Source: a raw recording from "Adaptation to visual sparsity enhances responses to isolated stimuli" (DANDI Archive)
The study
The authors use two-photon calcium imaging in the optic lobe of living, head-fixed fruit flies viewing light and dark patterns. They ask how neurons of the ON (brightening) and OFF (darkening) motion pathways adapt to stimulus sparsity, that is, whether contrast changes are rare and isolated or dense.

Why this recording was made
It is one of many, covering several cell types (others include L1, Tm1 and Mi1); nobody chose it for what it shows. A female, 2-7 days old, expresses GCaMP6f (brighter = more calcium) in a subset of direction-selective T4/T5 neurons by SPARC labelling (nSyb-PhiC31; R59E08, SPARC-I-GC6f; R42F06). One plane. Top: fluorescence, fixed contrast. Bottom: difference from each pixel's median in the clip (grey none, white brighter, black dimmer). First 59.69 s of a 17 min recording; 195 frames, each averaging 4 raw frames, about 0.31 s apart at the stated 13 frames/s (the file also carries a conflicting rate of 3). Background subtracted and smoothed; faster changes are blurred. Stimulus identity and times, scale and orientation are not recorded. Speckle is photon noise; paired black and white edges may be tissue motion, faint stripes stray stimulus light. Bleaching was not corrected.
Question for this movie: does calcium in the labelled T4/T5 neurons change during this minute and, if so, where, when and for how long?

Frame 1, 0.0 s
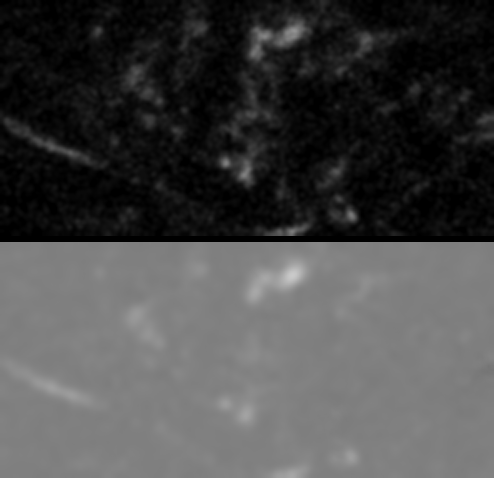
T4 and T5 neurons are the first strongly direction-selective cells in the fly's motion pathways. From other work, T4 dendrites in the inner medulla compare brightening signals from neighbouring columns, while T5 dendrites in the lobula do so for darkening. Both send axons to the lobula plate, where four layers represent four directions of motion. Depolarisation opens voltage-gated calcium channels, and GCaMP6f reports the calcium that enters; its decay takes a few tenths of a second or more, so brief events blur together here. SPARC labels only some of the cells, so separate arbors can be followed. The experiment probes how activity adapts to rare or dense contrast changes.

The recording opens with calcium apparently raised in some labelled neurites. A pair of adjoining patches, probably arbors or terminals, stands furthest above its median; a long thin neurite, probably an axon or connecting fibre, and several smaller patches are also raised. Faint processes on the opposite side from that neurite sit near their medians, so the elevation is uneven. A small ring-like profile may be a cell body. Uncorrected bleaching could exaggerate early brightness, and one frame cannot separate that from a visual response, spontaneous activity or slow decline.

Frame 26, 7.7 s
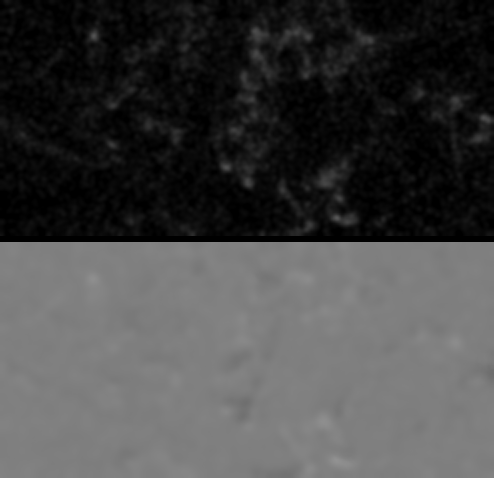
The calcium elevation that opened the recording is over by about 1.2 s. The paired patches, the long neurite and the smaller raised patches have all dropped close to their medians, and none returns to its opening level in the frames through 7.7 s. The long neurite can still be traced as a thin, sharp line, so it remains in the plane with less signal. A fall this quick fits calcium being pumped out and buffered after input ended, with GCaMP6f releasing its calcium. Because the loss was much larger in some neurites than in others, uniform bleaching is a poor explanation. The rise preceded the clip, so its cause cannot be read here.

Afterwards most labelled neurons stay near baseline. One varicosity beyond the central arbor, raised in the opening frame, fluctuates and roughly doubles again around 3 s. Photon noise in unlabelled tissue, which stray stimulus light would raise, stays low until about 7.5 s, so the screen was probably dark and steady. At 7.7 s the faint paired light and dark edges along the central arbors probably reflect slight tissue movement, not new calcium entry.

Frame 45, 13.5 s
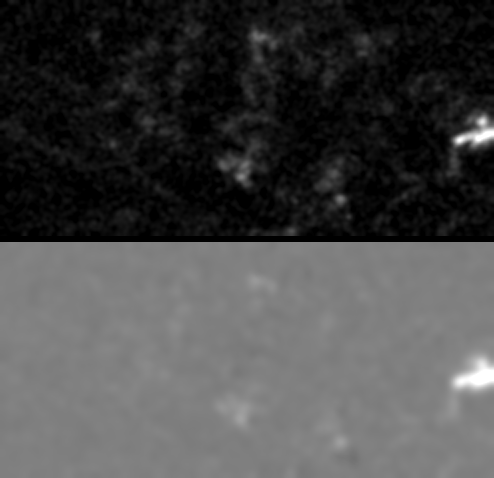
Calcium now rises in four separate groups of labelled T4/T5 neurites, one after another, probably because a brightening edge crosses their receptive fields. The long neurite comes first, climbing weakly from about 9 s to five times its median at 11.1 s. A cluster of varicosities at the end of the central arbor loads abruptly between 11.4 and 11.7 s. A neighbouring cluster and a fine process beside it follow at 12.3-12.6 s, and a branched neurite at the field's edge at 13.5 s, with weaker signal in a thin attached process. The rises are large, local and on already visible sites, so tissue movement is a poor explanation.

Each of the two clusters loses most of its signal in about a second, fitting brief calcium entry followed by clearance. The ordered progress fits a pattern crossing neighbouring receptive fields, since the optic lobe is retinotopic in other work (PMC5582866). Photon noise in unlabelled tissue rises from about 8 to 13.5 s, as stray light from a brightening screen would make it. Two other flies with the same labelling show that noise rise and a similarly ordered wave of activity at the same seconds, which makes spontaneous activity unlikely. The stimulus itself is not recorded.

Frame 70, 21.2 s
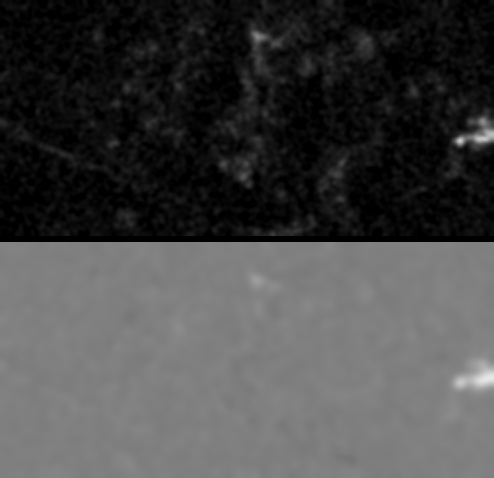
The branched neurite at the field's edge holds its calcium well above baseline for the whole interval, unlike the two clusters that recovered in about a second. Its signal falls by about 14.5 s, climbs back to its earlier peak near 18 s, stays high to about 20 s and is lower at 21.2 s. Slow GCaMP6f decay alone would not refill it, so calcium entry probably continues or recurs before clearance is complete. Photon noise in unlabelled tissue stays high until about 20 s, so the screen probably remained bright. Sustained drive by local brightness therefore probably holds this neurite up. Some inputs to T4 and T5 do keep responding after a brightness step in other work (PMC7069908). The neurite keeps its position, which argues against sideways drift, but small focal shifts could add to the fluctuations.

The rest of the population behaves differently. One tip of the central arbor rises in repeated pulses, near 14.5, 16.6 and 18.2 s, reaching two to three times its median before falling by 20.0 s, while the cluster at its other end settles toward its median. Weak patches among the fainter processes are too brief to separate from movement or noise. Activity therefore remains local, with no field-wide response.

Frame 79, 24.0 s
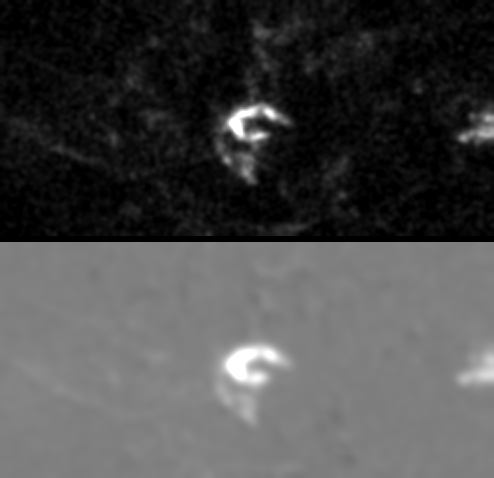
A neurite in the middle of the central arbor takes up calcium abruptly, giving one of the strongest rises so far. It is near its median at 23.4 s, and by 24.0 s a sharply bounded hook stands about nine times above it, with weaker signal in a curved process and the adjoining end cluster. So large a rise within about 0.6 s fits strong depolarisation opening voltage-gated channels, probably in one cell's dendrite or terminal. Tissue movement is unlikely, because neighbouring processes barely shift.

Smaller events come first: the arbor's opposite tip is raised until 22.2 s and back near its median by 22.8 s, while the end cluster rises modestly at 21.8-23.1 s and fades before joining the large event. The edge neurite stays raised, strongest around 22.8 s and lower by 24.0 s, so its calcium does not follow the hook's.

Photon noise in unlabelled tissue has been falling since about 21 s, as it would if the screen were darkening, and strong activity also begins at about this second in two other flies with the same labelling. A darkening pattern therefore probably drives the hook, though the stimulus record is missing.

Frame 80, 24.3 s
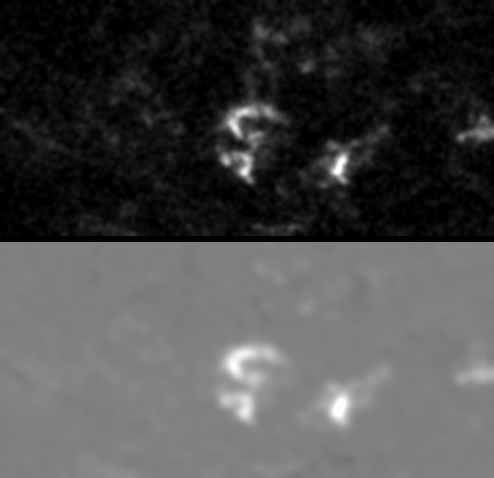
Calcium entry has now shifted to other T4/T5 neurites while the hook is already recovering. All parts of the hook lose about half their excess signal within one 0.3 s frame, so its peak was brief and clearance, with GCaMP6f releasing calcium, now outpaces entry. Over the same step the adjoining end cluster brightens instead of fading with it. The two are therefore probably different cells, or compartments of one cell receiving different input.

A separate arbor across the gap, near its median at 24.0 s, loads abruptly, with weaker calcium in fine branches and a thin process leading away. It lies beside the neighbouring cluster that was active at 12.6 s but has a different shape, so it is probably another neurite. Focal drift could dim one structure and brighten another, but hardly explains so large a local rise. The edge neurite declines. Staggered peaks across neighbouring arbors fit a stimulus crossing successive receptive fields, and the outward order matches the one seen at 11-13.5 s, this time while the screen was probably darkening.

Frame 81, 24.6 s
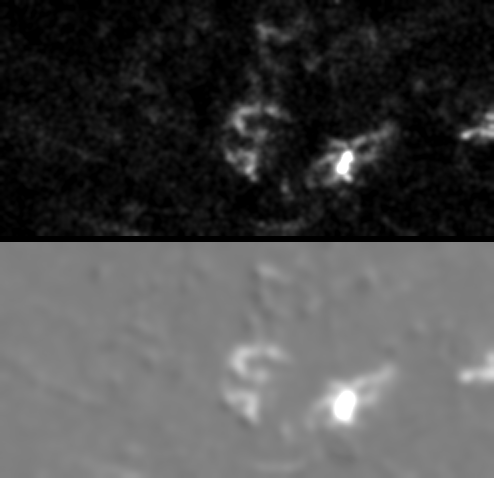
The arbor across the gap keeps gaining calcium, so entry there still outpaces clearance more than 0.3 s after its onset. Its core is now the strongest signal so far and saturates the display, while fine branches on both sides and the process leading away, now resolved as two strands, have filled in. Core and branches rise together closely enough to belong to one depolarising cell, with calcium channels opening in the thin branches too. Which part leads cannot be told: parts of the core saturate in both frames, and the outgoing process had already reached about three quarters of its present level at 24.3 s. Neighbouring cells overlapping would look similar.

The hook keeps fading, and the end cluster now falls as well, so it peaked about one frame after the hook. This supports staggered activation, though each frame averages about 0.3 s. All labelled structures shift slightly together, indicating small tissue movement; that cannot explain opposite changes in neighbouring arbors, and the edge neurite's modest brightening remains after allowing for it.

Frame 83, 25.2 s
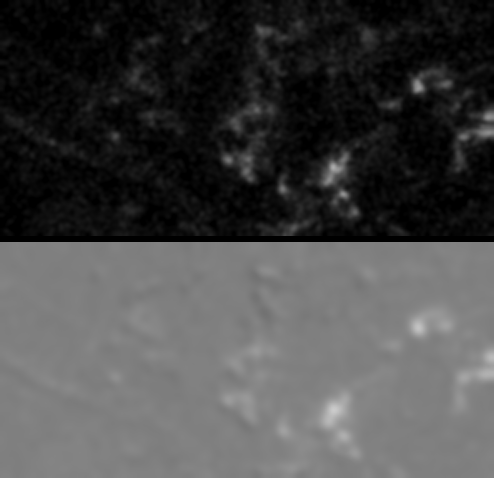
The arbor across the gap has stopped gaining calcium and is clearing it, while a new, arched neurite farther out toward the edge neurite has loaded. The arbor's core drops out of saturation and keeps falling. Its fine branches and outgoing strands look almost gone only because they were dimmer: from 24.9 to 25.2 s core and branches lose similar fractions of their signal, as one cell sharing its depolarisation would. The arch rises about fourfold by 24.9 s and holds at 25.2 s, when small varicosities beside the arbor's core are also raised.

Peaks have now passed from hook to end cluster to arbor to arch, the outward order of 11-13.5 s at a similar pace. That favours a stimulus crossing retinotopic neighbours, and two other flies with the same labelling show ordered waves in these same seconds. The edge neurite, raised since 13.5 s, begins to fall as the wave reaches it. The brain is displaced slightly sideways here, but the central arbor keeps its familiar pattern and the arch stays raised once the shift is allowed for, so a change of focal plane is not needed to explain these events.

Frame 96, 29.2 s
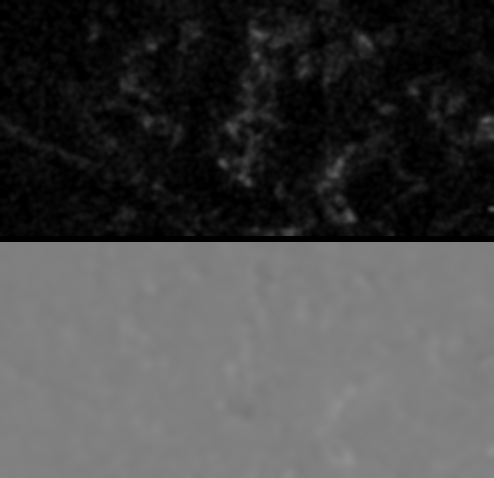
The edge neurite's long calcium elevation, seen since 13.5 s, ends as the outward wave passes. It loses most of its excess by 25.8 s and reaches baseline by about 26.5 s, fitting the end of calcium entry followed by clearance. Photon noise in unlabelled tissue has fallen back to its low level by 26 s, so the screen is probably dark again; this neurite was raised only while it was bright. The arch clears over the same steps.

The core of the arbor across the gap clears without a second rise. What is strong beside it at 25.8 s is the neighbouring cluster that was active at 12.6 s, showing the same pattern of varicosities and fading over about a second. It therefore takes up calcium a little after the core, probably as a separate cell.

One outer varicosity does the opposite of the edge neurite. Near baseline until 24.9 s, it rises about fourfold at 25.2 s and stays raised, with dips near 28.0 and 29.2 s. Slow clearance would not last this long, so entry probably continues or recurs. It may be driven by sustained local darkness, as the edge neurite was by brightness.

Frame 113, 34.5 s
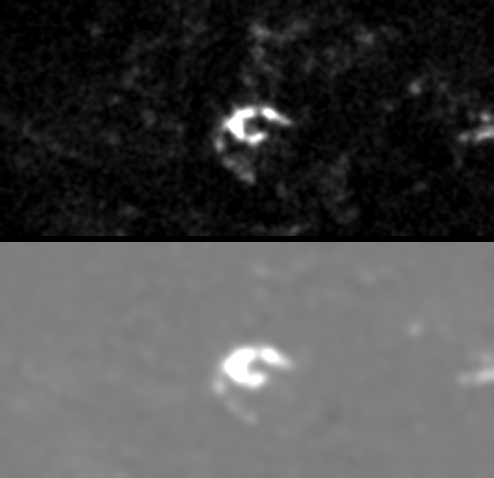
Strong calcium entry returns to the labelled T4/T5 neurons after several quiet seconds, ending in a large rise in the 24.0 s hook. It is near its median at 34.2 s, but by 34.5 s its curved branches saturate the display in the same shape as before, with a weaker rise in the adjoining end cluster. Strong depolarisation probably does this.

Activity builds up elsewhere first. The edge neurite reloads by 32.6 s and stays partly raised. The arched neurite of 25.2 s, now seen as a compact varicosity with trailing branches, is saturated from 32.9 to 33.5 s and has recovered most of the way by 34.5 s. The outer varicosity, raised since 25.2 s, falls to baseline between 32.3 and 33.5 s, just as the edge neurite comes up.

This inward order reverses the earlier ones, and photon noise in unlabelled tissue begins to climb from about 32 s. A brightening edge moving the opposite way is therefore the likeliest cause, and two other flies with the same labelling show a reversed wave at this time. The arbor between arch and hook shows no strong response, as expected of a cell tuned to the other direction or to darkening.

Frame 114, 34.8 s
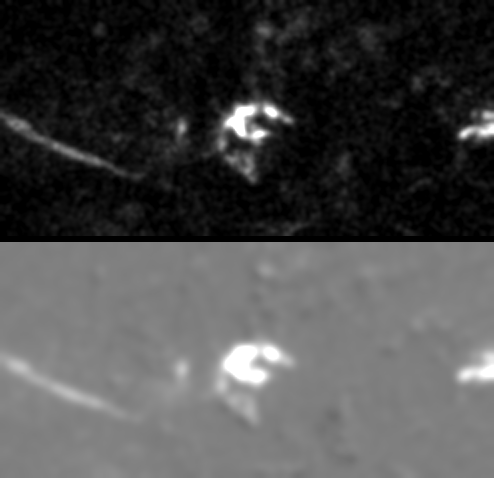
The hook neurite holds its large calcium load while the inward wave of activity reaches a new cell, the one with the long neurite. The hook still saturates the display 0.3 s after its peak was first seen, whereas at 24.3 s it had already lost much of its signal. Entry may therefore be lasting longer this time, although saturation hides modest changes.

The long neurite rises about fivefold along its whole visible length in one frame, together with a small patch between it and the hook. Calcium channels opening along a depolarised axon would fill it this quickly. The arbors shift slightly together, but sideways within the plane: the central arbor keeps its pattern, and the neurite was already a thin, sharp line in its usual place before it brightened. A focal shift is therefore a poor explanation. The end cluster keeps brightening, and the small varicosity from 33.5 s fades. The edge neurite also doubles its signal, consistent with renewed calcium entry while the screen is probably still brightening.

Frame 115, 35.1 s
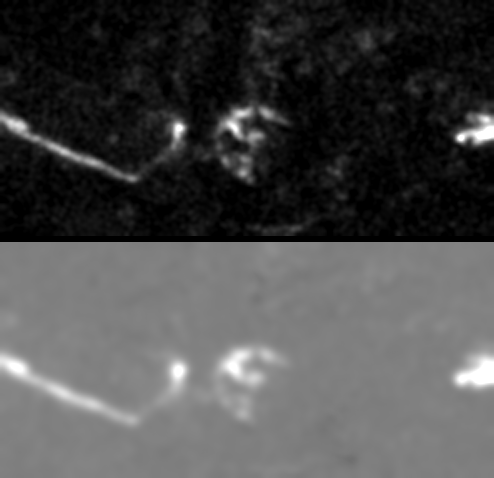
The long neurite and the small patch beside the hook now appear to be one continuous process. The neurite brightens further along its whole length, to roughly nine to fifteen times its resting signal, the patch brightens with it, and a faint bent segment joins them. They are therefore probably an axon or connecting fibre and its swelling in a single cell. Calcium entry through that cell's depolarised membrane raises both over two frames. The neurite keeps its resting position and width as it brightens, so movement into focus would not account for the rise, though the dim bend may lie partly outside the plane.

The hook drops out of saturation, losing about half its excess and uncovering thin separate branches, so its high phase lasted only about half a second before clearance took over. The end cluster does not fade with it, again suggesting a separate cell or compartment. The edge neurite grows stronger still, so its calcium is rising as the hook's falls.

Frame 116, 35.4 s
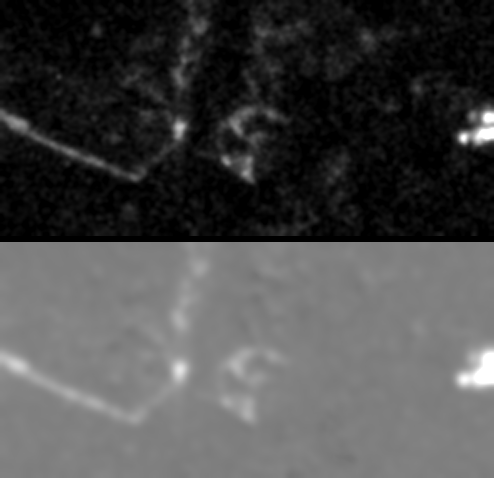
The hook keeps clearing calcium, halving its remaining excess in 0.3 s, while the end cluster holds its signal and shows a sharper triangular pattern. Their separation again suggests different cells or compartments.

Activity moves on to a beaded process beyond the small swelling, roughly in line with it, with faint strands fanning out nearby. Its beads rise from near baseline to several times their resting signal one frame after the neurite and swelling peaked, so they are probably varicosities newly loaded with calcium. The long neurite and swelling fade in the same step, each keeping its place and losing close to half or a third of its excess, the rate at which the hook clears. Calcium leaving one process as it enters the next explains this without a change of focus. The link between neurite and swelling, now a thin, nearly straight line, strengthens the case that they belong to one cell. Whether the beaded process is its continuation or a later-responding neighbour is unclear.

The edge neurite stays very bright and resolves into separate rounded varicosities, so sustained calcium entry is probable there, while slight movement may sharpen them.

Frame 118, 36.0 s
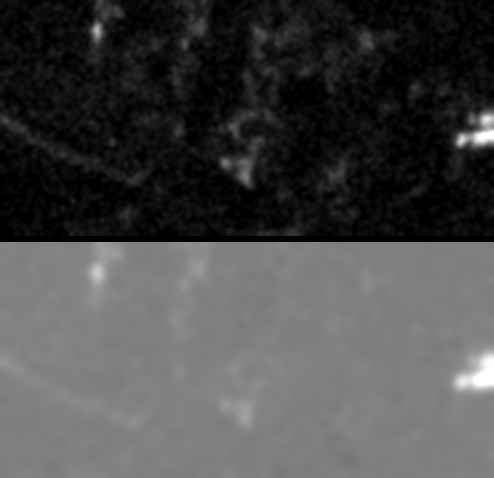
The cell with the long neurite clears its calcium as a unit, while calcium rises in a varicosity farther along. The neurite, its thin bent link and the swelling roughly halve by 35.7 s and again by 36.0 s, and the beaded process, which peaked a frame later, fades behind them. They keep their places, and the hook cleared at nearly the same rate, so pumping and buffering blurred by GCaMP6f's own decay is the likeliest cause.

The new varicosity, beyond the beaded process, is faint at first, slightly raised at 35.7 s and strong by 36.0 s, with weaker signal in adjoining strands. Such a local rise at an already visible site probably reflects new calcium entry. It extends the inward order, from arch to hook to long neurite to beads to this varicosity, over about three seconds, as a brightening edge crossing successive receptive fields would.

The hook fades to near baseline while the end cluster peaks at 35.7 s and stays modestly raised, again recovering separately. The edge neurite remains saturated, so its entry probably continues or recurs, but smaller changes there are hidden.

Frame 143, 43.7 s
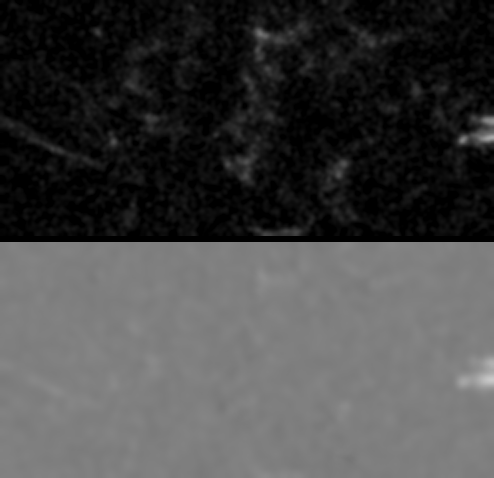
The population quietens while the edge neurite slowly gives up its calcium, so activity that began around 32.6-34.8 s outlasts every other response in this bout. The neurite is still saturated at 37.2 s, slightly weaker at 38.5 s and far lower by 39.4-40.0 s, rises again about twofold at 41.5-41.8 s and remains above its median at 43.7 s. GCaMP6f decay alone should not take this long, so entry probably continued or recurred. Its varicosities blur at 40.0-41.2 s and resolve again by 41.8 s, so defocus probably deepened the dip and enlarged the later rise. Photon noise in unlabelled tissue stays high throughout, so the screen was probably bright, as it was during this neurite's first long elevation.

Elsewhere, events are brief. The 36.0 s varicosity is back at baseline by 37.2 s. The end cluster rises alone at 41.2 s and recovers by 42.5 s, probably a small calcium event, though faint dark patches nearby indicate some movement. The long neurite brightens again, three- to fourfold, at 38.2-38.5 s, and its swelling about doubles with it while the beads barely change. This is another, weaker calcium event in that cell.

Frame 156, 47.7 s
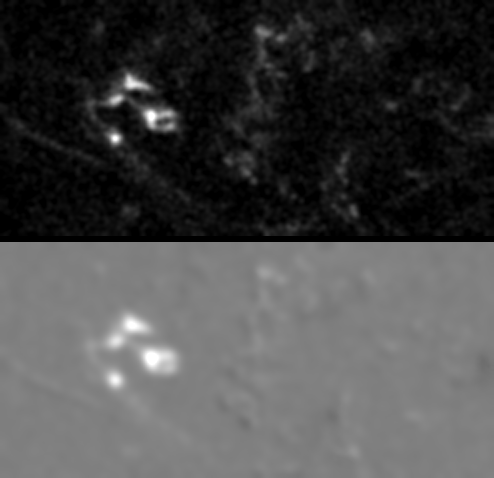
Calcium entry moves inward through successive T4/T5 neurites and ends in an abrupt rise in a previously quiet group between the long neurite and the central arbor. The edge neurite stays raised until 44.9 s, then loses most of its signal by 45.5 s. A small curved process between it and the arbor across the gap is active at 45.5-45.8 s. The outer varicosity then saturates at 45.8 s, one of the strongest rises of the recording, with a further varicosity following at 46.2 s. That one has largely recovered by 47.1 s, but the outer varicosity has not. The group is near baseline at 47.1 s, and by 47.7 s several varicosities and a loop are strongly raised. Thin strands join some of them, so they probably belong to one cell's dendrite or terminal. The long neurite barely brightens, so it is probably not this cell's axon.

This inward order repeats the direction of 32.6-36 s. Photon noise in unlabelled tissue is falling again from about 46 s, as for a darkening screen, and does so at the same time in two other flies. A dark edge moving inward is therefore the likeliest cause; separate flashes would have to mimic its order.

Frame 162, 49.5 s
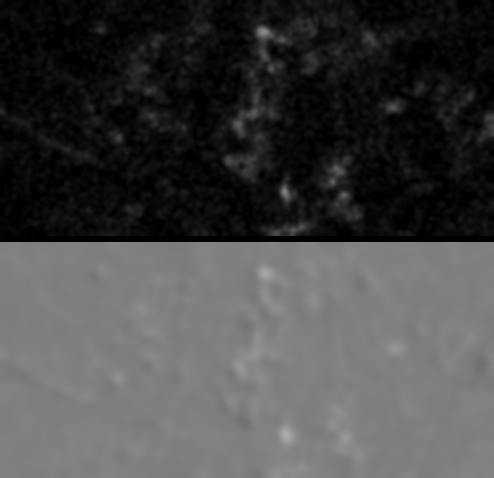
The group that loaded abruptly at 47.7 s now clears its calcium steadily, so this was a single brief event without detectable renewed entry. Its varicosities and loop lose roughly half their excess by 48.0 s, fade through 48.6 s and are almost at baseline by 48.9 s. That pace fits pumping and buffering blurred by GCaMP6f's own decay. The parts fall nearly in parallel and stay in place, which supports one cell with a shared depolarisation, although several cells driven together would look similar. The contrast with the edge neurite's many seconds of elevation probably reflects different input, not different clearance alone.

A cluster at one end of the central arbor rises weakly at 48.0 s, then subsides. Just beyond it, a small varicosity becomes visible at 48.9 s and is clearly raised at 49.2-49.5 s, probably through local calcium entry. Weaker rises at the arbor's opposite tip and in neighbouring processes at 49.5 s may partly be tissue movement. Activity on both sides of the earlier group gives no clear sweep direction.

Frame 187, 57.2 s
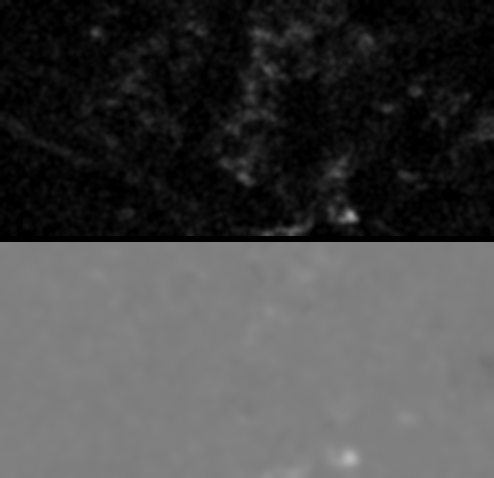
A single varicosity, at the outer end of the arbor across the gap, holds raised calcium for the whole interval while most labelled T4/T5 neurites stay near baseline. Since saturating at 45.8 s it has not returned to its earlier baseline; it is moderately raised at 49.5-52 s, strongest from 53.5 to 55.4 s, lower at 56.0-56.6 s and strong again at 57.2 s. One brief entry followed by clearance would have faded sooner, so entry probably continues or recurs. Photon noise in unlabelled tissue has fallen to its low level by about 51 s, so the screen is probably dark, as it was during this varicosity's elevation from 25.2 to 32.3 s. Sustained drive by local darkness is a plausible cause. The varicosity changes from a rounded patch to a compact wedge with a dim neighbour, so a focal shift may shape the smaller fluctuations.

The cluster active at 12.6 s rises modestly near 50.2 s and is quiet by 51.1 s. The small varicosity raised at 49.5 s is back near baseline by 50.8 s, as is the central arbor's tip. Another small process nearby rises weakly near 54.5 s, and a neurite at the field's border rises modestly at 57.2 s.

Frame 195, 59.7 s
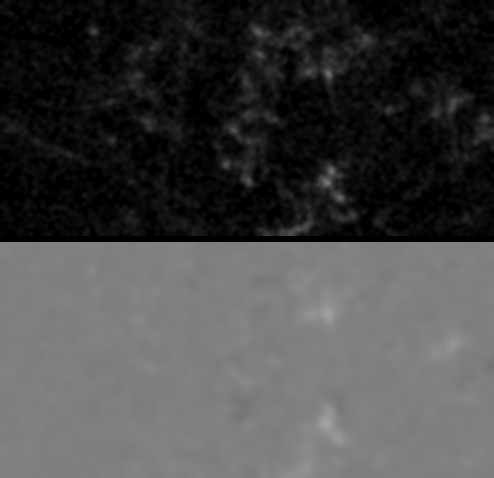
Calcium activity shifts from the outer varicosity to several other T4/T5 neurites. The varicosity is still raised at 57.5 s but near baseline by 58.2 s, when the cluster last seen at 50.2 s, in the inner part of the arbor across the gap, the border neurite and a small process between them are strongly raised. The border neurite stays high at 58.5 s and declines by 59.7 s. The cluster weakens by 58.8 s, partly recovers at 59.4 s and remains raised, so entry may recur there. A branched patch farther across rises at 59.4 s, as does a small site near the central arbor's opposite tip, which is strongest, with a thin process, at 59.7 s. The tissue barely moves, so focal exchange is an unlikely explanation.

Photon noise in unlabelled tissue climbs again from about 57 s, so the screen is probably brightening, and the order of these rises runs along a different axis from earlier waves. Across this minute, calcium rises locally, but in ordered waves while the screen probably brightens or darkens, twice outward and then twice inward. Moving light and dark edges explain this well, whereas spontaneous activity would not keep the same times in other flies.

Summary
T4 and T5 neurons compute the direction of brightening and darkening edges, respectively, in other work (PMC7069908). Their input depolarises them and opens calcium channels; GCaMP6f reports the calcium before pumps and buffers remove it. Here most sparsely labelled neurites stayed near baseline between four ordered waves. An initial elevation was gone by about 1.2 s. At 11-13.5 s calcium rose in turn in the long neurite, an end cluster, a neighbouring cluster and an edge neurite. At 23.7-25.2 s the hook, end cluster, an arbor across the gap and an arch followed in the same outward order. At 32.6-36 s the order reversed: edge neurite and arch, hook, long neurite, beads and a far varicosity. At 45.5-47.7 s activity again ran inward, from a curved process and outer varicosity to a group beyond the central arbor. A fifth bout began near 57 s. The edge neurite stayed raised from 13.5 to about 25.5 s and from 32.6 to about 45 s; the outer varicosity from 25.2 to 32.3 s and from 45.8 to 57.5 s. Slight sideways movement accompanied some bouts without explaining them.

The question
Yes, calcium changes, in separate neurites rather than across the field. Brief events roughly halve every 0.3 s and last about one second; the sustained ones last seven to twelve. The stimulus is probably the cause. Photon noise in unlabelled tissue, which stray stimulus light raises, climbs at about 8-13.5, 32-38 and from 57 s and falls at about 21-26 and 46-51 s, and the waves fall within these changes. Two other flies with the same labelling show the same noise time course and, where enough sites responded, waves that reverse in the same way. Moving bright and dark edges are thus a good inference, not a record. The movie cannot separate T4 from T5 or test adaptation to sparsity, and saturation and 0.3 s averaging blur peaks and durations.

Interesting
First, the edge neurite is raised when the screen is probably bright and the outer varicosity when it is probably dark, each switching as a wave passes. They may receive sustained input about local brightness, as some T4/T5 inputs carry in other work (PMC7069908). I am fairly sure of the alternation and less sure of the cause; uniform light steps recorded with stimulus times would test it.

Second, the hook and end cluster behave separately: the cluster peaks after the hook at 24.3 s, outlasts it at 35.4-36.0 s and rises alone at 41.2 s. They are probably different cells, or independent compartments of one. My confidence is moderate; a z-stack with single-cell photoactivation would decide.

Third, the hook and arch respond both during darkening, with the outward wave, and during brightening, with the inward one. T4 and T5 cells usually prefer one polarity and one direction, so T4 and T5 processes may overlap here, or these cells may be less selective than expected. The repeat in the hook is clear, with nearly the same shape; its meaning is open. Bright and dark edges in each direction, with the cells' full shapes traced, would test it.

